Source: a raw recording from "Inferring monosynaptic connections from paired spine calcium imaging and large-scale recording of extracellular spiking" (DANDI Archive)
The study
Neurons from embryonic Wistar rat cortex are grown on a microelectrode array chip with 26,400 electrodes. Calcium in dendrites and spines is imaged while about 1,000 electrodes record spiking across the network. The authors ask whether the neuron driving a given spine can be identified by matching the spine's calcium signal to the recorded spike trains.

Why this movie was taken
It is one of a collection of paired recordings made for that matching. Activity is spontaneous; no stimulus or drug is recorded. One grey panel shows the whole field in a single spinning-disk confocal plane. The calcium indicator is not named; cell bodies, dendrites and spines brighten when calcium rises. The faint regular grid is the chip's electrodes. In parallel, 59 units were sorted from the electrode signals, not necessarily from cells in view. Imaging ran at 9.8 frames/s; three raw frames are averaged per movie frame (about 0.31 s each) and pixels binned 2x2, so brief events are blurred and fine spines may be hard to resolve. The clip is an excerpt (raw frames 372-911 of 1032), 0 to 54.92 s, 180 frames. Contrast is fixed, gamma 0.6; motion and bleaching are uncorrected. Scale is not recorded; the view may be rotated or mirrored.

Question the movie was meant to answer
Which structures in the field change in calcium signal during spontaneous activity, when, and do they change together or separately?

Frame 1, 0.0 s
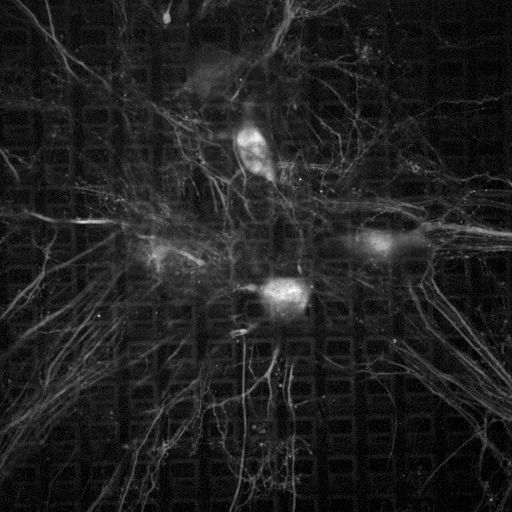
This is a network of embryonic rat cortical neurons that has wired itself on an electrode chip and fires without any stimulus. When a neuron spikes, voltage-gated channels let calcium into its soma and, if spikes back-propagate, its dendrites. A glutamatergic input can instead raise calcium in a single spine, mainly through NMDA receptors. In cultures like this, recurrent excitation often recruits many cells into shared bursts, so the question is whether these structures will light up as a network, cell by cell, or branch by branch.

Two labelled somata dominate the centre: an elongated one that tapers into a thin process running toward its rounder neighbour, which gives off a short, thick process of its own. Hazier cell bodies on either side lie out of the confocal plane. Long neurites run together in loose fascicles toward the edges, while finer, beaded branches, probably partly axonal, cross between them. Most dendrites are dim, and the bright stretch of neurite to the left may be active or simply well labelled and in focus. Brightness in one frame mixes indicator amount, thickness and calcium, so the bright somata cannot yet be called active; the network may be between bursts, but only changes over time will show that.

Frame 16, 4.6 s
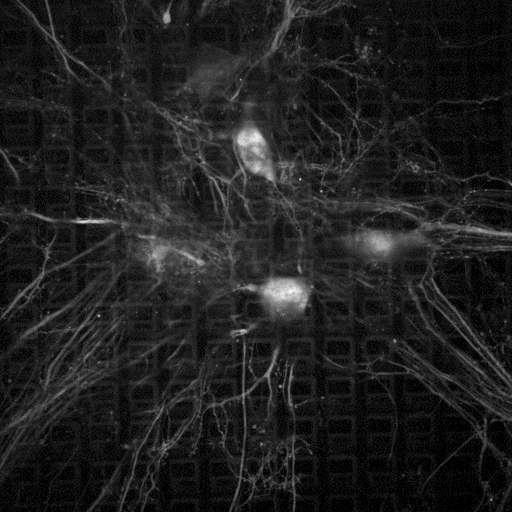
The network stays quiet: over these 4.6 s no soma, dendrite or fascicle shows a calcium rise that stands out from frame-to-frame flicker. The two central somata, the hazier cells beside them and the bright neurite to the left all hold nearly the same level. A burst shared by these cells would be expected to lift many somata and dendrites at once, then decay over a second or so with most indicators, and neither phase appears.

This steadiness favours the earlier alternative that the bright cells and neurite are simply well filled and in focus. If they had been caught just after a burst, they should have dimmed by now. Steady tonic firing could also hold calcium at a plateau, so a flat signal does not prove silence. Isolated spikes or single-spine inputs may also be lost in the averaging. Probably the network is between bursts, with recurrent excitation not yet strong enough to ignite one, and this stretch serves as a working baseline.

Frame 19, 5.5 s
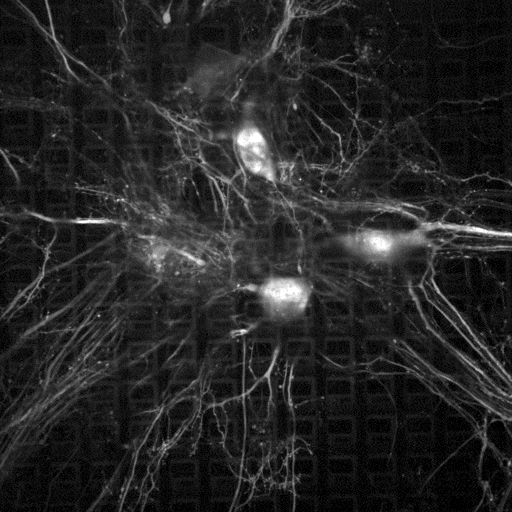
The network fires its first shared burst. Calcium begins to rise faintly by 4.9 s, peaks at 5.2 s in both central somata, the hazy soma to their right, beaded neurites and fascicles on every side, and is already falling at 5.5 s. The electrode grid does not brighten with them, so this is not a change in illumination, and the chip records a firing peak at 5.0 s. Recurrent excitation probably pushed many cells to spike within a few hundred milliseconds, too fast here to show which led. The cells' back-propagating spikes and synaptic input cannot be separated in their dendrites.

Recovery is uneven. By 5.5 s the fine branches and beads around the left-hand cell have lost about three-quarters of their rise, while the central somata keep about half of theirs and the right-hand soma about two-thirds. Thin neurites usually clear calcium faster because they have more membrane per volume, though some cells may also still be firing. The broad, hazy cell body above the elongated soma also brightens and recovers with the burst. Its signal is small because it lies out of the plane or is weakly labelled, but it is recruited like the others, so it is probably a neuron.

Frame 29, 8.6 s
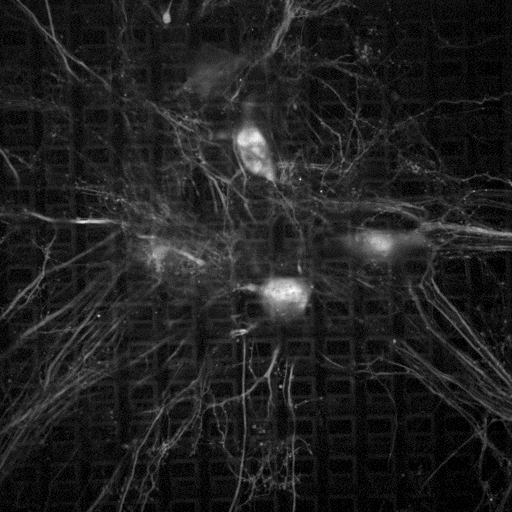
The network fires a smaller second event soon after its first burst, then recovers. Calcium was already falling at 5.8 s when it rises again to a weak peak at 6.4 s in the hazy upper body, the elongated soma with its branches, and the right-hand soma; the electrodes record a firing peak at 6.2 s. The round soma and most beads around the left-hand cell keep clearing through it. The same network can therefore follow a full burst within about 1.2 s with one that recruits only some of its cells. Residual depression may explain the weak recruitment, though this does not show which synapses are depressed.

After 6.4 s the cells clear calcium together. The right-hand soma falls fastest until about 7.7 s and is still slightly above baseline at 8.6 s, while thin branches are nearly at rest. Pumps, exchangers and internal stores probably remove the calcium, while the indicator's slow unbinding and any residual spiking could stretch the tail. Depressed synapses and after-hyperpolarizing potassium currents commonly end bursts in such cultures, but calcium imaging cannot show either here. The punctate cluster to the right of the elongated soma falls with the network, with no clear event of its own.

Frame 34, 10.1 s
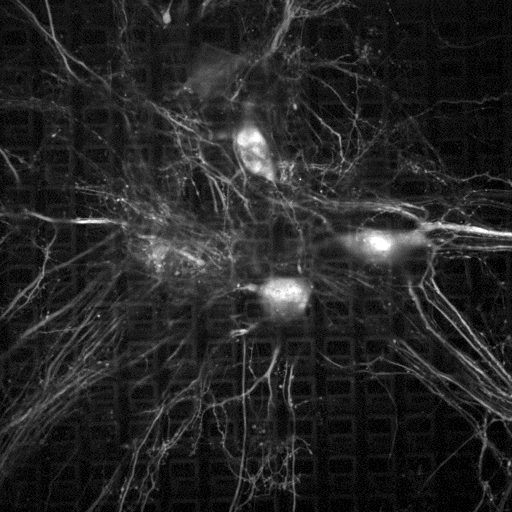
The network fires a second full burst about 4.6 s after the first and 3.4 s after the weaker event at 6.4 s. Neurites around the left-hand cell and the right-hand soma brighten slightly at 9.5 s, but the shared peak comes at 9.8 s, when branches, fascicles and somata rise everywhere within one frame, too fast to show which cell leads. Synaptic vesicle recovery and fading potassium currents probably help set the pause, though so few events cannot establish a rhythm.

Much the same structures respond as in the first burst, including both central somata and the smooth process of the left-hand cell. The hazy upper body rises as much as it did the first time, which supports a recruited neuron rather than a silent or glial cell. Recovery is again uneven: by 10.1 s the beaded branches have lost about three-quarters of their calcium rise and the central somata more than half, while the right-hand soma keeps at least three-quarters and the thick processes beside it more than half. The punctate cluster beside the elongated soma flares with everything else, so it shows no sign of separate synaptic activity.

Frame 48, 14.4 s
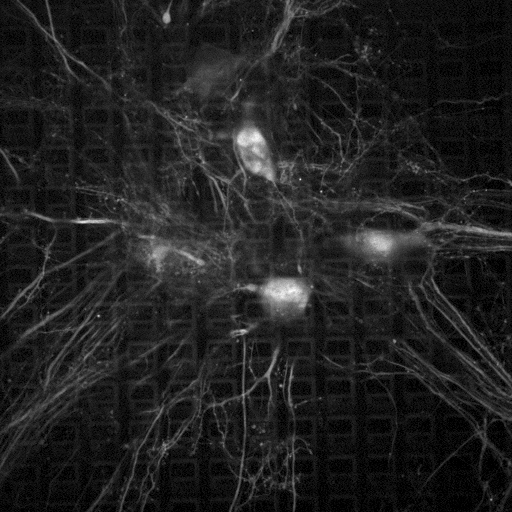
The network fires a third shared burst by 11.4 to 11.7 s, only about 2 s after the second, then recovers without another. The right-hand soma, its fascicles, the elongated soma and the beaded branches around the left-hand cell flare together, but the round soma does not join, though it rose strongly in the first two bursts. Shared bursts therefore recruit different sets of cells. Enough releasable vesicles and excitability must return within 2 s for part of the network, and ignition probably depends on chance spiking in a partly recovered circuit. Network events in cortical cultures often come in series with short intervals, attributed to facilitation working against depression and slower adaptation (PMC3795681, with inhibition blocked).

At 11.0 s the right-hand soma had not finished clearing calcium, so the new influx adds to a residue. It stays bright at 12.3 s, when the beaded branches have largely faded, and dims through 14.4 s. The smooth process of the left-hand cell responds far less than in the first two bursts, so that cell too may have dropped out. The beads carry most of that region's response and may belong partly to other neurons' axons or spiny dendrites.

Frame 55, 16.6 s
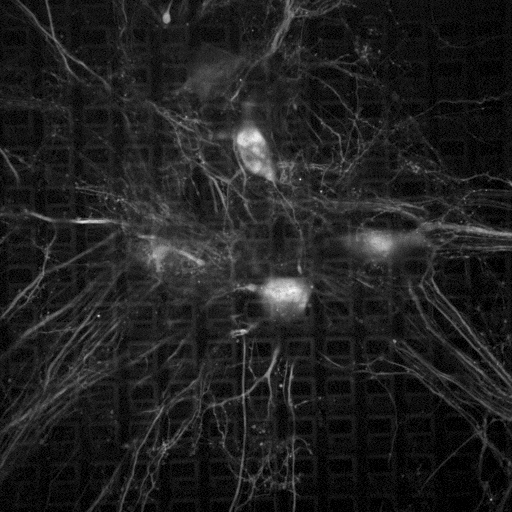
The network stays between bursts, and the right-hand soma is still clearing calcium from the last two. It dims gradually from 14.4 to 16.6 s, while the central somata, the smooth process of the left-hand cell and most neurites hold nearly steady. General bleaching should have dimmed these too, so the slow loss belongs mainly to this cell.

Its calcium falls along a smooth curve with a time constant of about 1.4 s, with no step or shoulder that would mark a fresh load. A large cell body with little membrane for its volume would recover this way. Heavy buffering, slow release from mitochondria or firing at a declining rate could add to the tail; imaging alone cannot separate these. Its tail after the first burst cannot serve as a clean comparison, because a weaker event reloaded the cell about a second later.

The quiet gap, now about 5 s, is already longer than any between earlier events without a new ignition, supporting irregular timing. No branch or punctate cluster brightens on its own.

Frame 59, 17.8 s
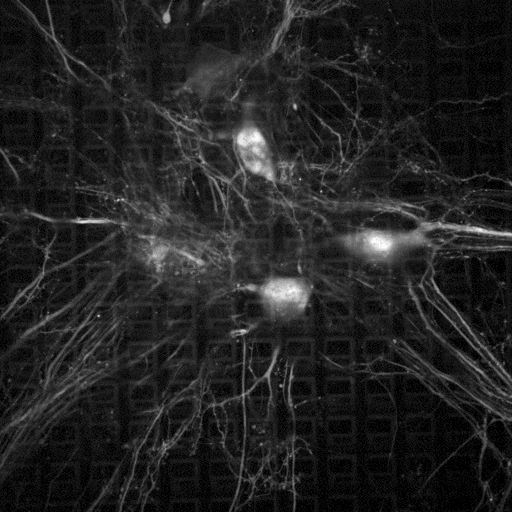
The network fires a fourth full burst, about 5.5 s after the third and the longest pause so far, so full bursts have come about 2 to 5.5 s apart. Calcium lifts slightly at 16.9 s in the right-hand soma, the beads and the elongated soma alike, probably the burst's start caught late in the averaging window, and peaks everywhere at 17.2 s. No cell can be named as leader. The round soma joins again, but with only about a third of its first-burst rise.

By 17.8 s the beaded branches around the left-hand cell have lost nearly nine-tenths of their signal, while the right-hand soma still holds at least half and the thick processes beside it about a quarter. Several of these processes fork from the soma's right end, so part of what I called a fascicle is probably this cell's own dendrites, slower to clear because they are thick.

A small punctum to the right of the elongated soma's upper end behaves differently: it falls at 17.5 s with everything else, then brightens again by itself at 17.8 s. This is the first local event seen. A late spike in its parent axon, if it is a bouton, or a delayed input, if it is a dendritic swelling, could reload it.

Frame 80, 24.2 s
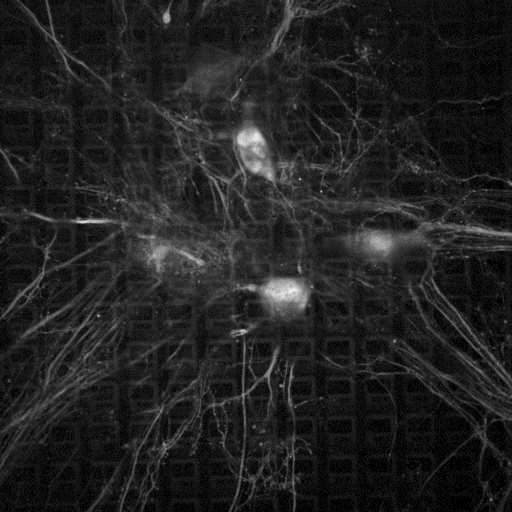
The network is in its longest pause so far: about 7 s have passed since the fourth burst peaked, against a previous maximum of 5.5 s. The whole field stays at rest through 24.2 s with no weak or partial event. Recovery from depression alone therefore does not set the timing, since the network has re-ignited after 2 s; chance spiking is probably failing to recruit enough cells.

The right-hand soma loses calcium fastest before 19.0 s, slows through about 21 s, then holds nearly steady. Its time constant, about 1.4 s, matches the one after the closely spaced pair, so a second load within 2 s did not slow its clearance: the pumps and buffers of this cell were not visibly overwhelmed. The thick processes at its right end dim sooner than the soma, as expected if some are its dendrites with more membrane for their volume. The punctum near the elongated soma, after its extra rise at 17.8 s, also fades smoothly and shows no further event of its own. The central somata barely change.

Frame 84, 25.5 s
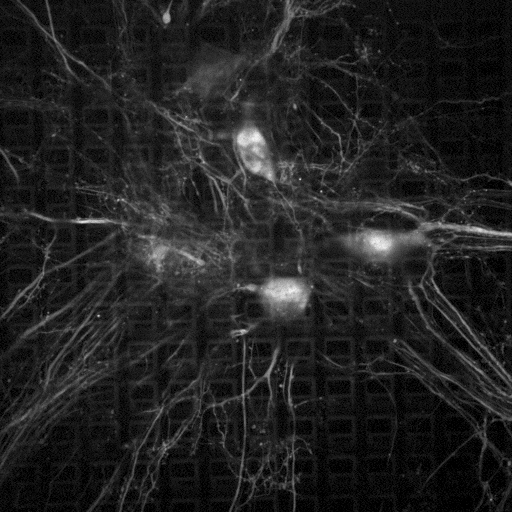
The network fires its fifth shared burst, peaking at 24.9 s, about 7.7 s after the fourth and ending the longest pause so far. Calcium is already up at 24.5 s in the right-hand soma, its thick processes, the beaded branches around the left-hand cell and the branches near the elongated soma. The burst therefore appears across the field within one averaged frame, again hiding any leader.

At the peak, many separate beads flare over the left-hand cell and outshine its smooth process. By 25.5 s they have mostly cleared, and that process stands out again. This supports the idea that the beads belong to other neurons' axons or to spines, though the two cannot be told apart here.

The right-hand soma and its thick processes stay raised together, as in earlier bursts. The round central soma and the forked neurite below it change little. If that neurite is its own, strong somatic label alone may not explain the weak response, and this cell may be firing less.

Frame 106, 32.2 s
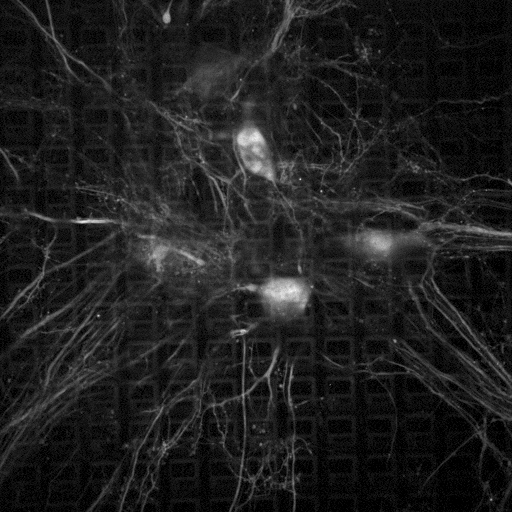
The network fires a partial shared burst at 27.9 s, about 3 s after the fifth, with a different set of cells. The hazy upper body responds most, nearly twice as strongly as in the fifth burst, and its own processes brighten, so it is a neuron. The elongated soma and the right-hand soma with its branches rise clearly, but the beads around the left-hand cell gain only about a quarter of their previous rise, and the round soma hardly any. The electrodes record a firing peak at 27.9 s almost as large as in full bursts, so much of the network was active and the cells in view were partly bypassed. Which neurons a burst reaches evidently varies.

The right-hand soma, close to baseline at 27.6 s, is reloaded by this burst and then clears within about 2 s. At 30.4 s the hazy neuron and its processes brighten again, weakly and almost alone, with a small firing peak on the electrodes at 30.2 s. The field is then quiet until 32.2 s. The smooth process of the left-hand cell and the bright neurite beyond it hold steady, which argues against bleaching. No isolated spine event is resolved, but weak inputs could escape detection at this resolution.

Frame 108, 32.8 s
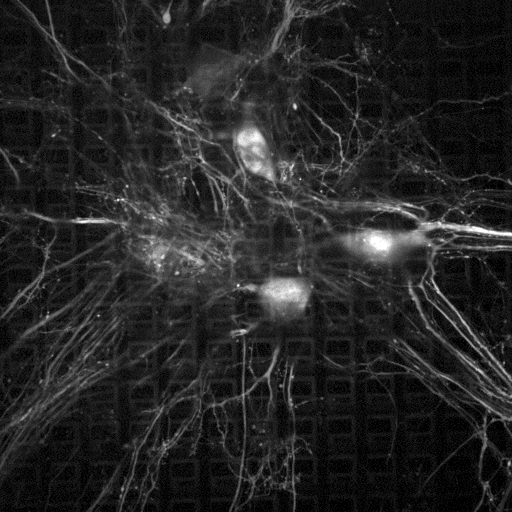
The network fires its sixth full burst, with calcium at baseline at 32.2 s and peaking at 32.5 s. It comes about 7.6 s after the last full burst but only 4.6 s after the partial one at 27.9 s, so the network was not resting throughout and no long recovery time can be inferred.

The burst is widespread but selective. The right-hand soma, the thick processes at its right end and the branches descending from there flare together, strengthening the case that some are its dendrites. They clear at different rates: by 32.8 s the thin descending branches have lost about half their rise, much like the beads, while the soma keeps most of its own. The round soma and the forked neurite below it respond weakly, each with about a quarter of its first-burst rise; their responses shrink together, which suggests they are one cell. A thin branched neurite between them and the right-hand cell also rises only slightly. Small beads along a smooth vertical neurite beneath the round soma flare and largely fade while its shaft changes little. They could be spines receiving burst input or boutons of a crossing axon. The beads over the left-hand cell also fall quickly, again unmasking its smooth process.

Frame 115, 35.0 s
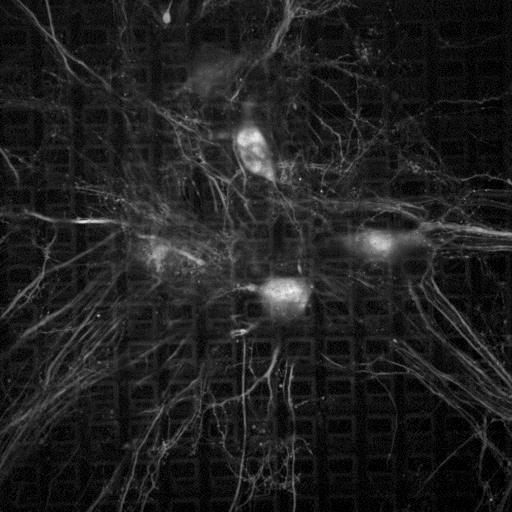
The network is recovering from its sixth burst when a small follow-up event holds up the clearance. Between 33.1 and 33.4 s the right-hand soma and its thick processes stop falling steadily, and the hazy upper neuron brightens slightly; the electrodes record a modest firing peak at 33.1 s. Most neurites do not rise, so this adds little calcium and recruits few of the cells in view, resembling the weak event that followed the first burst. After it, everything declines through 35.0 s without another ignition.

Recovery depends on the size of the compartment. About 0.6 s after the peak the thin descending branches hold only a quarter of their rise, like the beads over the left-hand cell, the thick processes nearly half, and the right-hand soma about three-quarters. That gradient fits pumps emptying thin branches first because they have more membrane for their volume, and does not require a special slow clearance in this cell. The round soma, only weakly loaded, returns quickly, and the smooth process of the left-hand cell is exposed again. The punctum near the elongated soma dims with the rest, with no separate event here.

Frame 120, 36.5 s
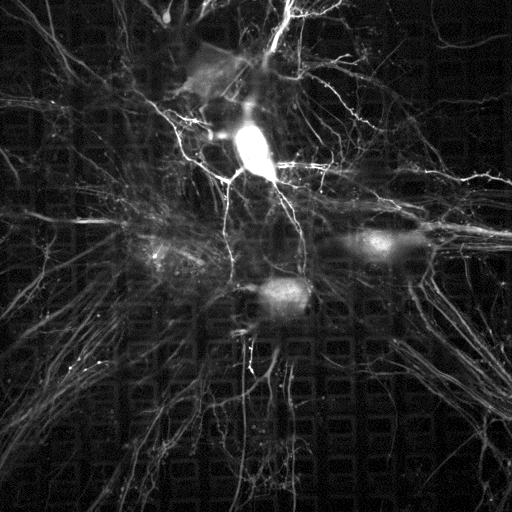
The elongated central neuron takes in a huge calcium load within a partial network burst. The event starts elsewhere: at 36.2 s the right-hand soma, its fascicles and descending branches already rise while the elongated soma is flat, and the electrodes record a firing peak at 36.3 s. By 36.5 s the elongated soma is saturated and branching dendrites around it blaze. It probably fired a high-frequency train, perhaps with dendritic calcium spikes, driven or released by the network activity that preceded it by up to a few hundred milliseconds; store release or a pathological depolarization is less likely, and its decay will help tell.

Recruitment is selective. The right-hand soma gains about two-fifths of a full-burst rise, the beads over the left-hand cell about a fifth, and the round soma and most lower-left fascicles almost nothing. The hazy upper neuron brightens strongly, partly perhaps from out-of-focus dendritic light. A few beads among the lower-left neurites and a short neurite below the round soma flare with the elongated cell and not at 36.2 s, so they are probably its axon or processes. In earlier bursts this cell rose clearly too, but much less, so those probably involved fewer spikes.

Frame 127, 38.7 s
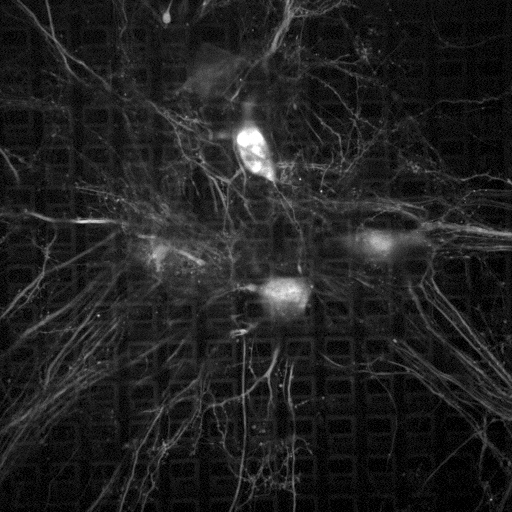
The elongated neuron is clearing its calcium from the outside in. Its thin lower and right-hand dendrites lose about four-fifths of their rise by 37.1 s, while the thicker trunk above the soma, probably its apical dendrite passing out of the plane, still holds about two-fifths. The soma stays saturated past 37.1 s, then dims enough to reveal darker patches inside, perhaps organelles or nucleus that hold less signal; at 38.7 s it is still well above baseline. This order fits membrane pumps emptying thin branches first. A prompt decline favours a brief spike train over sustained pathological depolarization, though store release is not excluded.

The short neurite below the round soma fades in step with the thin dendrites, which fits the same cell. The lower-left beads fade more slowly, with half their rise left at 37.1 s; they may be boutons with their own clearance. The right-hand soma, which took part in the burst, also returns to baseline, and the hazy upper neuron dims with it. The round soma never left rest. No further event follows by 38.7 s, so even this intense discharge does not quickly re-ignite the field.

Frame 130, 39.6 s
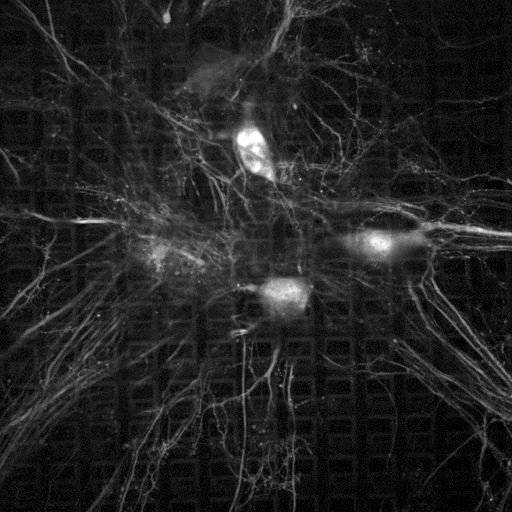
The network fires its seventh full burst, jumping from near baseline at 38.7 s to a peak at 39.0 s and falling by 39.3 s. It comes about 6.5 s after the sixth full burst and 2.5 s after the partial burst that carried the elongated neuron's large discharge. That gap is far too long for direct synaptic drive, though a slower influence on excitability is possible.

Branches around the elongated neuron flare again, much less than at 36.5 s, then fade quickly. Its soma, still loaded with calcium, adds a small rise and resumes dimming; part of it is saturated, so the rise is understated. This fits a few spikes or synaptic input in the burst, and shows the cell recovering rather than stuck in depolarization.

The round soma and the forked neurite below it are silent, although the right-hand soma, beads and fascicles respond almost fully and the hazy upper neuron joins. By 39.6 s the thin descending branches have cleared about as far as the beads over the left-hand cell, the thick processes hold more, and the right-hand soma most. The small punctum near the elongated soma again outlasts its neighbours.

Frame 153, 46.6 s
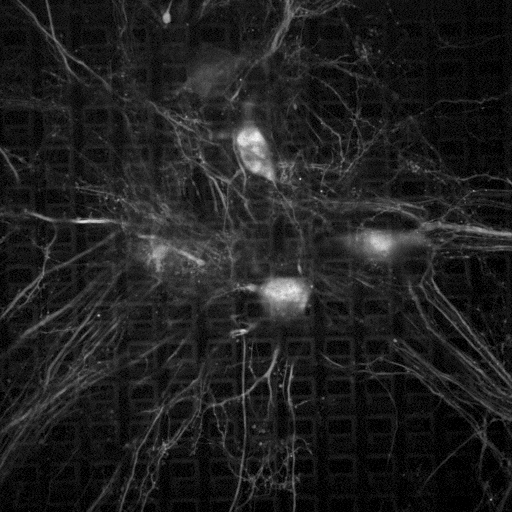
The network passes through a cluster of four events that recruit different cells. At 40.8 s the elongated neuron discharges strongly again, about 4 s after the first time. Its soma saturates over half its area, and the same dendrites, lower-left beads and short neurite below the round soma light up in the same proportions as before, strengthening the case that these belong to one cell. It does not act alone: the right-hand soma and its fascicles rise in the same frame, as does the hazy upper neuron. Thin dendrites are largely clear by 42.0 s, so this again looks like a brief spike train.

A weak event at 42.0 s touches the right-hand, hazy and elongated somata, and one at 43.0 s the right-hand and hazy neurons without a clear elongated response. A larger burst then builds from 43.9 to 44.2 s in the right-hand soma, the beads over the left-hand cell and the lower-left fascicles, which rise mostly in the second frame, while the elongated, hazy and round somata stay out. The electrodes record firing peaks at 40.6, 42.0, 42.8 and 43.9 s. The small punctum flares at 44.2 s but not at 40.8 s, so it probably belongs to another neuron.

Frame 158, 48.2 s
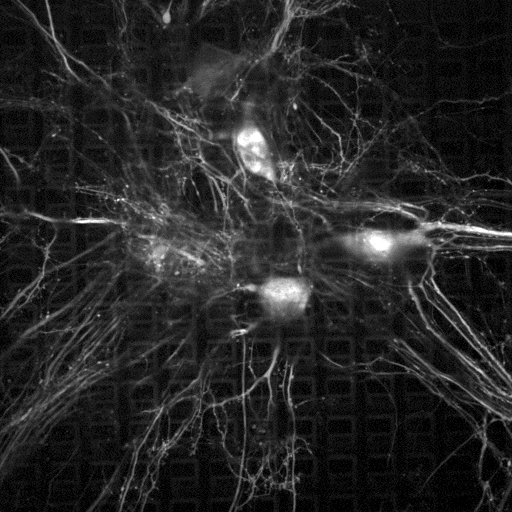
The network fires its ninth full burst, about 3.7 s after the burst at 44.2 s and well short of the longest pauses. It stays quiet through 47.6 s, then calcium peaks across the field within one averaged frame at 47.9 s, matching a firing peak on the electrodes at 47.8 s. The short pause argues against ignition becoming steadily rarer.

This burst recruits nearly every cell in view. The round soma, silent in the seventh and eighth bursts, rises strongly again together with the forked neurite below it. The two have now appeared and dropped out together burst after burst, so the neurite is probably this cell's dendrite, and the cell is recruited only by some bursts rather than unresponsive. The elongated neuron also rises clearly and the branches around it flare, though less than in its 36.5 s discharge. The hazy upper neuron, absent at 44.2 s, joins too.

By 48.2 s the beads over the left-hand cell and the thin descending branches have both lost about half their rise, while the right-hand soma and its thick processes hold most of theirs.

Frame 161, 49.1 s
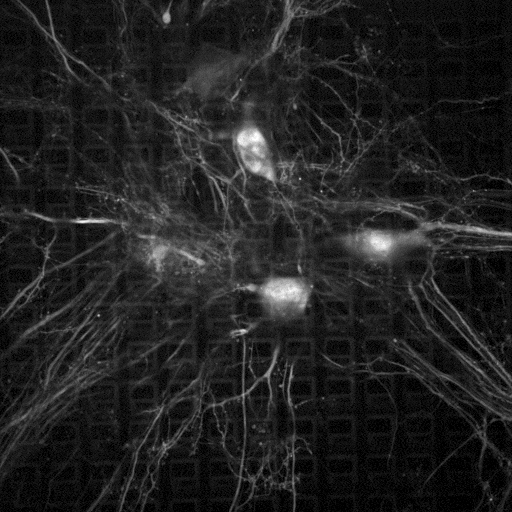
The network is clearing calcium from its ninth burst, and no further ignition appears within about 1.2 s of the peak. Clearance is graded by the size of the compartment. By 48.5 s the thin descending branches and the beads over the left-hand cell hold less than a fifth of their rise, the thick processes at the right-hand soma's end over a third, and the soma itself about three-quarters; at 49.1 s the soma still holds over a third. That difference fits pumps emptying thin branches sooner than a large cell body, so surface-to-volume can account for most of it, with buffering or residual firing as possible additions.

The elongated soma sheds most of its burst rise over the same second, and its branches dim with it, with no new large discharge. The round soma, recruited this time, also declines, losing most of its rise by 49.1 s. The loss follows which structures were loaded rather than bleaching. The last beads over the left-hand cell fade and expose its smooth process again. The small punctum near the elongated soma fades too, with no separate event here.

